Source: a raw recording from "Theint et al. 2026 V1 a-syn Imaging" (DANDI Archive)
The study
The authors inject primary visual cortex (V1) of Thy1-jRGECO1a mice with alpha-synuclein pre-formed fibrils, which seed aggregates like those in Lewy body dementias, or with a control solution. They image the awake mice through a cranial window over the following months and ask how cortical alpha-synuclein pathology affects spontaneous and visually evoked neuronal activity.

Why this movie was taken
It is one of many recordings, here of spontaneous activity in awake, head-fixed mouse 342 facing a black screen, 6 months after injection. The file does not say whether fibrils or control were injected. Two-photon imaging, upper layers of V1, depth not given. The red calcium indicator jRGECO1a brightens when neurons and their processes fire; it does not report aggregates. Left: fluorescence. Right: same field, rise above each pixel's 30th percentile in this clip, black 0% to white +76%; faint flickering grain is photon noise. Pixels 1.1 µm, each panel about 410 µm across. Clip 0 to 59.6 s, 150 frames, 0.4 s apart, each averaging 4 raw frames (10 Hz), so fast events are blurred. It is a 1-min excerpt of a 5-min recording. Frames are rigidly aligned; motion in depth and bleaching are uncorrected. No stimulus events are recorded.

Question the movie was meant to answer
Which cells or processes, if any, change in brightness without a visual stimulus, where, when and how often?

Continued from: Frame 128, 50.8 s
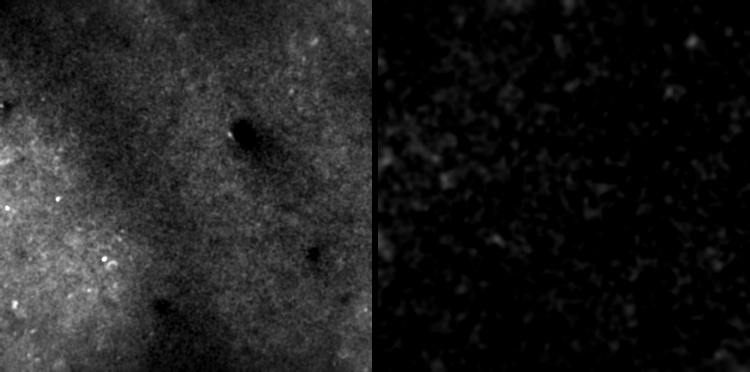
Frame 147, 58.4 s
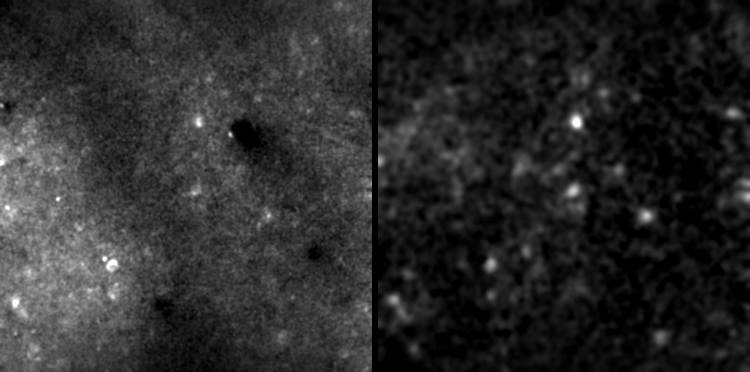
The neurons and neuropil go from near silence to one of the clip's more widespread active states. The neuropil is almost silent around the cluster at 52.0 and 56.0 s, with brief weak rises between. The cluster neuron fires at 51.2 to 51.6 s and has faded to its rim by 52.4 s, all within that quiet, so it needs no field-wide surge.

A soma above the cluster fires at 55.6 s: filled and very bright, it becomes a ring at 56.0 s and a faint ring at 56.4 s, in place, as calcium clears around its dark nucleus. It is the cell that flared at 16.8 s. Several small sites hundreds of micrometres away brighten in the same 55.6 s frame, so they may share input.

The cluster neuron surges at 56.4 to 56.8 s, declines, pushes up again at 58.0 s and is a dimmer ring at 58.4 s. A neighbour just outside the cluster, active at 7.2 s, rises abruptly at 57.2 s and fades over about 1.2 s.

By 58.4 s the neuropil rises broadly, most on the cluster side, as several compact sites appear between the cluster and the far edge, strongest beside the vessel. Shared input or arousal could recruit them, but their decay is unseen and no behaviour is recorded here.

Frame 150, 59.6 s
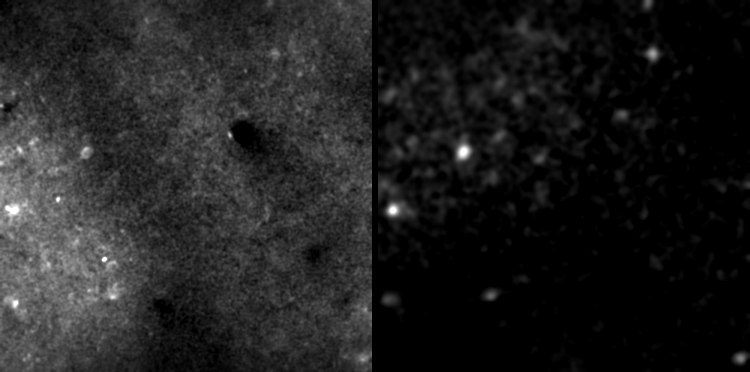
A shared burst of activity spreads through the neuropil and many neurons around the cluster, then stops abruptly. The cluster neuron itself is winding down, fading from a ring at 58.4 s to its rim by 59.2 s. The site beside the vessel stays bright at 58.8 s and fades in place by 59.2 s against rising neuropil, which favours a burst. Meanwhile the neuropil climbs to 59.2 s, most strongly on the cluster side and beyond it, and some twenty compact sites peak together in that frame. Common input is the likeliest cause; arousal or movement could supply it.

The soma above the cluster, active earlier at 2.0 and 39.2 s, is raised at 58.8 s, peaks at 59.2 s with a short process visible, and dims slightly in place; another near the edge stays bright. Their sustained calcium outlasts the neuropil, which falls by 9% at 59.6 s, most completely on the lower side. Such a fall within 0.4 s is within reach of jRGECO1a, though slight motion may add to it.

Across this clip, one neuron fires again and again, others fire briefly and mostly at different times, and a few moments of shared activity recruit many sites. Small depth motion cannot be excluded, and nothing here identifies the treatment.

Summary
Pyramidal neurons in awake V1 receive recurrent, long-range and arousal-related input even before a black screen. Their spikes admit calcium, which brightens jRGECO1a until the cell clears it. Here, one neuron in the bright cluster fired in bouts throughout: about 15 large rises, each reaching its peak over one to a few frames and halving in roughly 0.6 to 1.4 s. At rest it is a dim rim around an indicator-free nucleus; when active it looks filled, and processes leading from it brighten with it. Other somata and small sites fired more rarely, usually for about 1 s or less, at different times. Some recur in the same place and shape: the soma above the cluster at 2.0, 39.2 and 59.2 s, and a ring-shaped soma at 16.8 and 55.6 s. The neuropil alternated between near silence (20.4, 32.0–33.2 and, deepest, 47.2–48.4 s) and broad or regional rises, the last peaking at 59.2 s with some twenty sites and collapsing at 59.6 s, as changing shared input could produce. Depth motion is not needed to explain these events: small bright puncta, which should flicker most if the plane moved (PMC7318612), stayed nearly steady while somata changed. Small movements cannot be excluded.

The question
Yes, for this field and minute. Without a stimulus, somata, small sites and neuropil change brightness across the whole field. The cluster neuron is most active, with large rises beginning near 0.0, 1.6, 4.4, 11.6, 14.4, 17.2, 19.2, 24.4, 30.0, 33.6, 35.6, 43.2, 46.0, 51.2 and 56.4 s, and some bouts containing more than one burst. Also well supported are the neuron beside the dark gap at the cluster-side edge (40.8–43.2 s, with a second rise at 42.8 s), the site near the smaller gap (0.0, 12.4, 25.2 and 37.6 s), a site below the vessel (1.2, 15.2, 19.6 and 36.4 s), one above the cluster (19.6, 24.4 and 31.2 s), and a ring-shaped soma beyond the vessel once (34.0–34.8 s). Averaging to 0.4 s hides single spikes, so these are bursts, not spike counts. The neuropil haze dims by about 9% over the minute, perhaps bleaching, which makes early activity look stronger. One mouse of unknown treatment cannot show an effect of pathology.

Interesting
1. The cluster neuron rises with two far-corner sites and the site near the smaller gap (correlations 0.49 to 0.57 over the minute), but not with the neuropil haze of those sites or with several nearby somata. They may be a loosely coupled group sharing input. Moderate confidence; a small shared depth shift could add to it. Test: repeat the correlation over the full 5 minutes with a calcium-insensitive second fluorophore, running and pupil.

2. Neuropil rises sometimes favour one side (34.4, 42.0, 59.2 s) and stop within 0.4 s. In V1, neuropil is coherent over at least 200 µm (PMC5519560), so these may be edges of larger shared inputs. At 47.2 s the puncta kept their contrast as the haze fell, arguing against a change in illumination. Moderate confidence for the silence, low for its source. Test: wide-field imaging or a local field potential alongside.

3. Several very bright puncta, including the neuron's small partner, barely change. Lysosomes loaded with jRGECO1a, known from these indicators (PMC4846379, PMC6181368), are the likeliest explanation, with lipofuscin an alternative; nothing links them to alpha-synuclein. Test: emission spectra, unlabelled littermates, then matched post-mortem staining for LAMP-1, lipofuscin and phosphorylated alpha-synuclein.

